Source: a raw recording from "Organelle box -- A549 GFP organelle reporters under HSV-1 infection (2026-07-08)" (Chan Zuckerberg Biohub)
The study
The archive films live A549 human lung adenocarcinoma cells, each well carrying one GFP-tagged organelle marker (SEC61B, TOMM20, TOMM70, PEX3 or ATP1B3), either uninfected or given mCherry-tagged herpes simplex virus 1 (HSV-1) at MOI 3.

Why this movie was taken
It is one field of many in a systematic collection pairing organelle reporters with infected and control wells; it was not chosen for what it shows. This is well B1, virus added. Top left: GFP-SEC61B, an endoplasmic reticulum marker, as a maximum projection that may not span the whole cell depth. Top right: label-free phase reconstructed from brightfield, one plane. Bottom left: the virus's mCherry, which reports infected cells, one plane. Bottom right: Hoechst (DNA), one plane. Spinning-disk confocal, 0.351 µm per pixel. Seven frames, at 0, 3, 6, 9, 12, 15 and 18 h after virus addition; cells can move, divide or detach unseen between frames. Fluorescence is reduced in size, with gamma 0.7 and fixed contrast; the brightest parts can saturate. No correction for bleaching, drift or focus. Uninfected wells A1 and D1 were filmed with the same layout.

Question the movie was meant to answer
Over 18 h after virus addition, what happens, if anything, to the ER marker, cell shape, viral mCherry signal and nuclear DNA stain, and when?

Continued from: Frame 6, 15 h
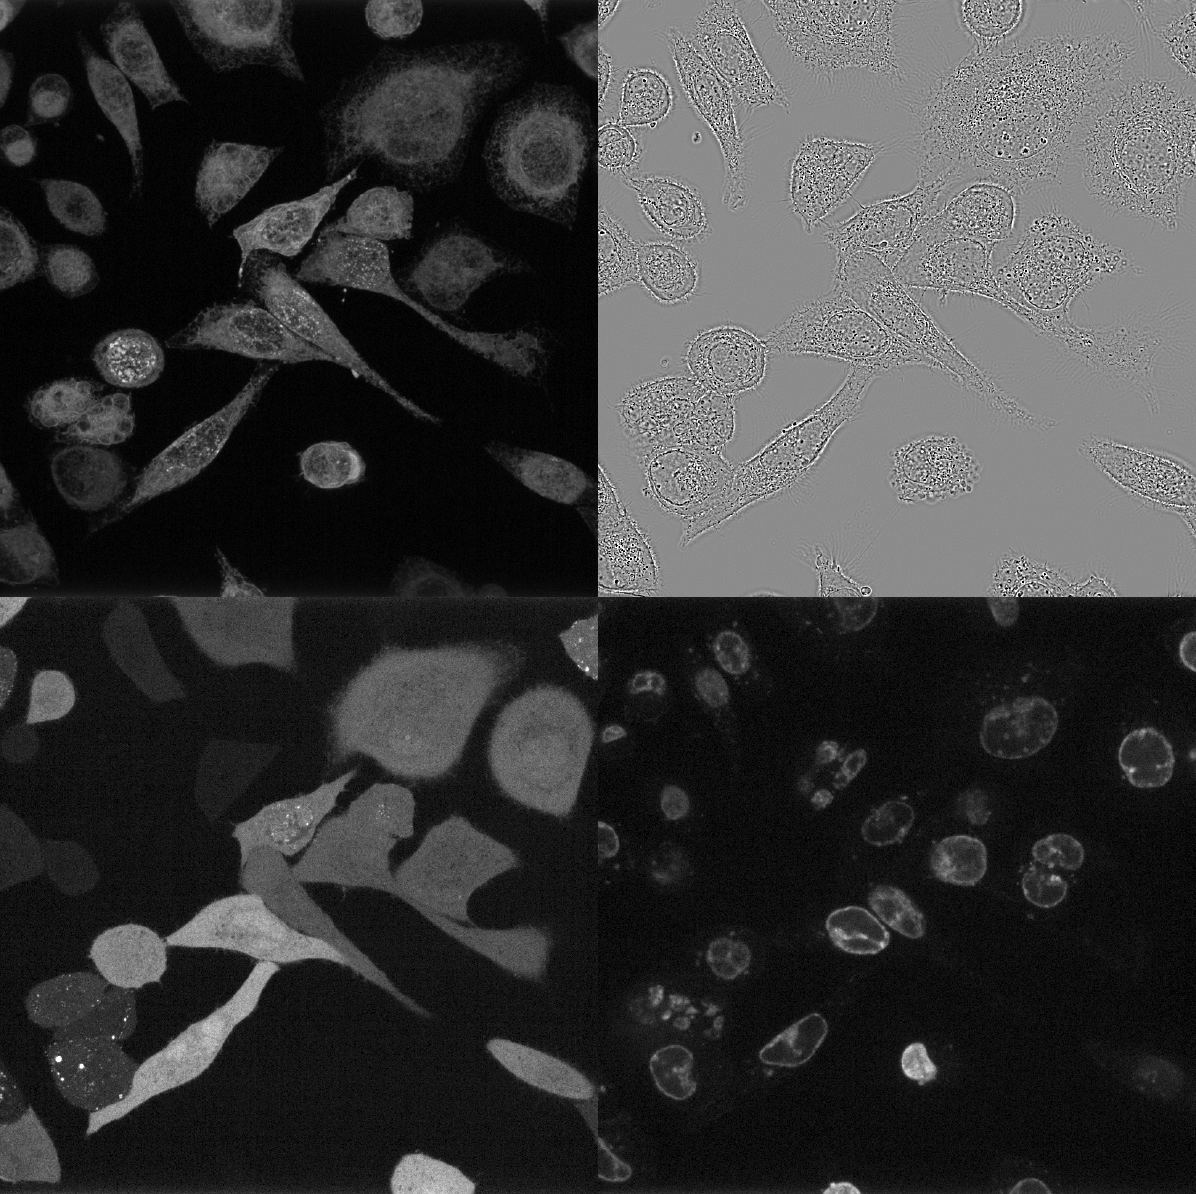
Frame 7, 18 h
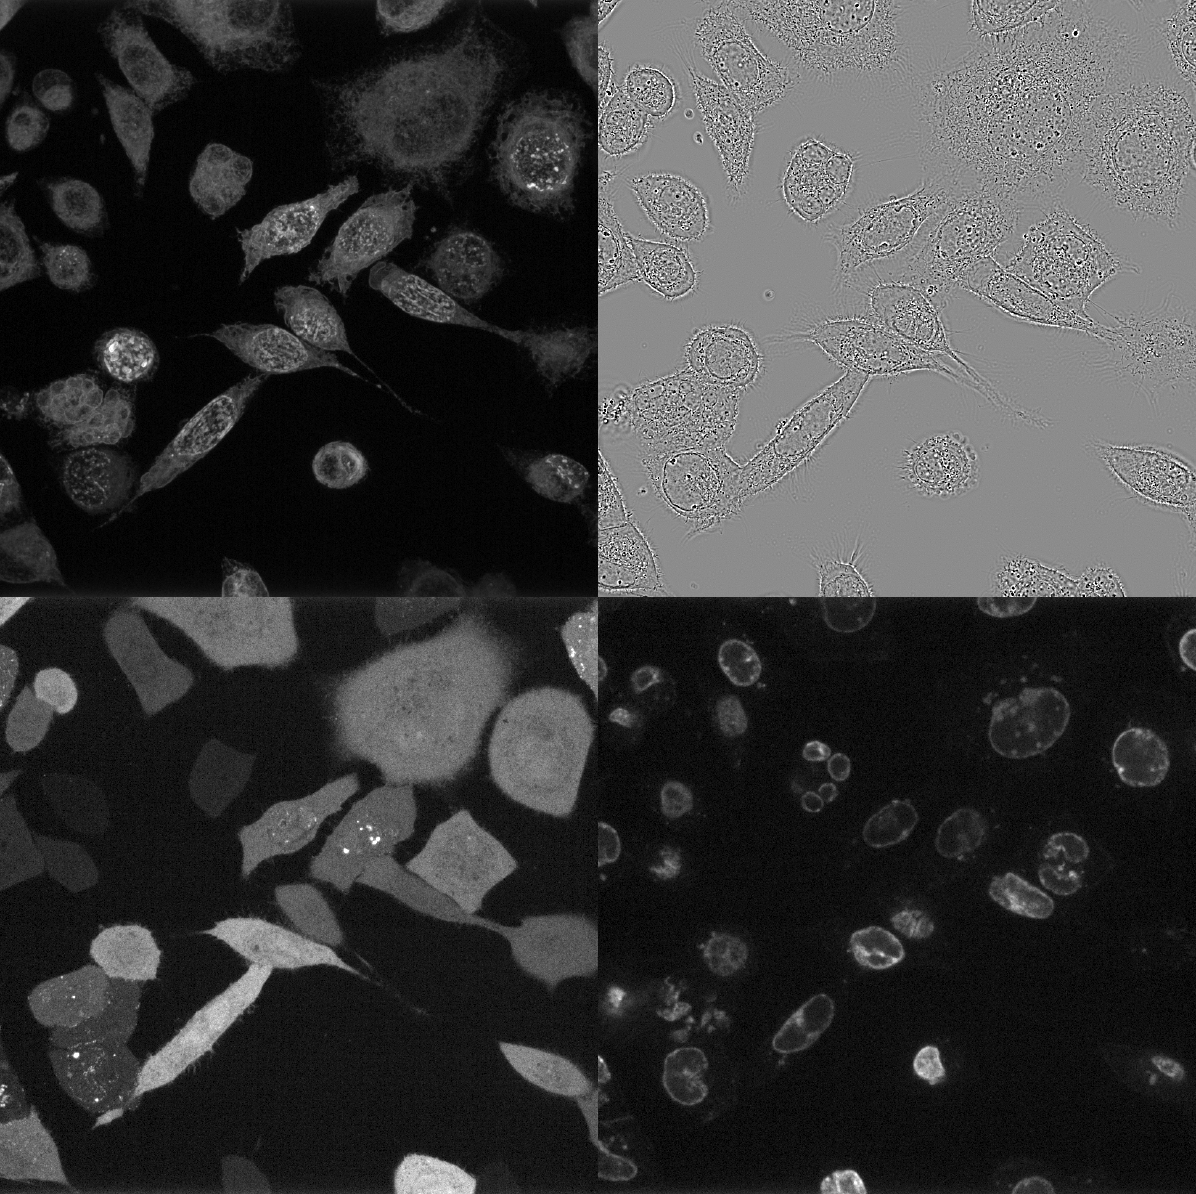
SEC61B clumping at the nucleus now spreads to about a dozen cells, while viral product keeps accumulating mainly in those that started late. The broad round cell beside the huge flat one gains coarse clumps over its nucleus and along its rim, yet stays spread and keeps its peripheral mesh. Spindles, tapered cells and even a dim lower-cluster cell carry clumps or strands within the nuclear outline, while fine ER texture fades elsewhere in the field's cells. The change is therefore centred on the nuclear envelope or the ER against it, and needs neither rounding nor bright mCherry. HSV-1 capsids bud through nuclear membranes, which fold and proliferate when the viral kinase Us3 is missing [PMC6681629], so membrane remodelling during egress is a plausible cause; ER stress or glycoprotein load could also contribute. The projection cannot place the clumps in depth.

mCherry changes little in the brightest cells but rises in several dimmer ones. In the re-spread central cell large puncta form within the nuclear outline, while those in its neighbour dim, so nuclear viral foci are dynamic.

Adhesion weakens locally: one long cell withdraws its tail, leaving thin fibres, and a faintly expressing cell rounds up, its already separate nuclear bodies now each rimmed by Hoechst. Most expressing cells remain attached with rim-stained nuclei, so by 18 h remodelling is extensive without obvious widespread lysis.

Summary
HSV-1 uses the nucleus to copy its DNA and the ER and nuclear envelope to make glycoproteins and export capsids, so this movie follows host compartments the virus depends on. No cell showed mCherry at 0 or 3 h; two or three rose just above background at 6 h. By then most cells had contracted, cutting the covered area by about a third. Several re-spread by 9 to 15 h while expressing viral product, but the field never recovered, whereas uninfected cells kept spreading and multiplying.

By 9 h roughly ten cells expressed mCherry clearly and about five faintly. Expression then strengthened and reached most cells by 15 to 18 h, unevenly. Hoechst moved to nuclear rims and strands around dark interiors from 9 h, and in more cells by 15 h, which fits replication compartments displacing host chromatin [PMC6832731]. The ER first kept its mesh, with dense perinuclear collars. SEC61B then clumped over the nuclei of five or six cells at 15 h and about a dozen at 18 h. Most cells stayed attached, without widespread lysis.

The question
The movie largely answers this. The order is clear at 3 h resolution: contraction and the first trace of mCherry by 6 h, widespread mCherry and chromatin rims by 9 h, and SEC61B clumping at nuclei at 15 to 18 h. Shape responses are mixed: many expressing cells elongate or spread, while a few round up. The frames at 6, 9, 15 and 18 h show this best.

Three uninfected fields from wells A1 and D1 show no contraction at 6 h, no mCherry, no new widespread chromatin rims and no SEC61B clumping, while two other virus-treated fields, one from each of wells B1 and C1, repeat all four. These changes therefore go with virus addition, although early contraction could come from the inoculum as well as infection. Hoechst falls to about a third by 6 h here but keeps 70% or more in uninfected fields, so bleaching explains only part; single-plane focus still affects dimming and the apparent timing of rims. No molecular cause is reported.

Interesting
1. SEC61B clumps sit over the nucleus and do not simply follow mCherry level. The broad round cell already expresses at 15 h but clumps only by 18 h, the similarly bright huge flat cell does not clump, and a dim lower-cluster cell does. Clumping may mark a later stage, perhaps nuclear-envelope remodelling during capsid egress. The location is firm in projection, the meaning moderate; test with frequent z-stacks, nuclear-envelope and late viral markers, ER-stress reporters and a replication inhibitor.

2. A spindle cell rounds up at 9 h and has several separate nuclear bodies at 15 h, rim-stained by 18 h. Two lower-cluster cells have similar fragmented nuclei from 9 h. Failed mitosis could explain both, and their low mCherry may mean that division delays expression or that infection came late. Low to moderate confidence, since mitosis was not seen; test with minute-scale chromatin and spindle imaging.

3. Both nuclei of the binucleate cell look rimmed at 9 h, when its mCherry is still faint, and clearly so at 15 h. Shared cytoplasm may synchronise them, or each may have received genomes. The observation is firm, the mechanism speculative; test with labelled viral genomes and ICP8 imaging at varied MOI.

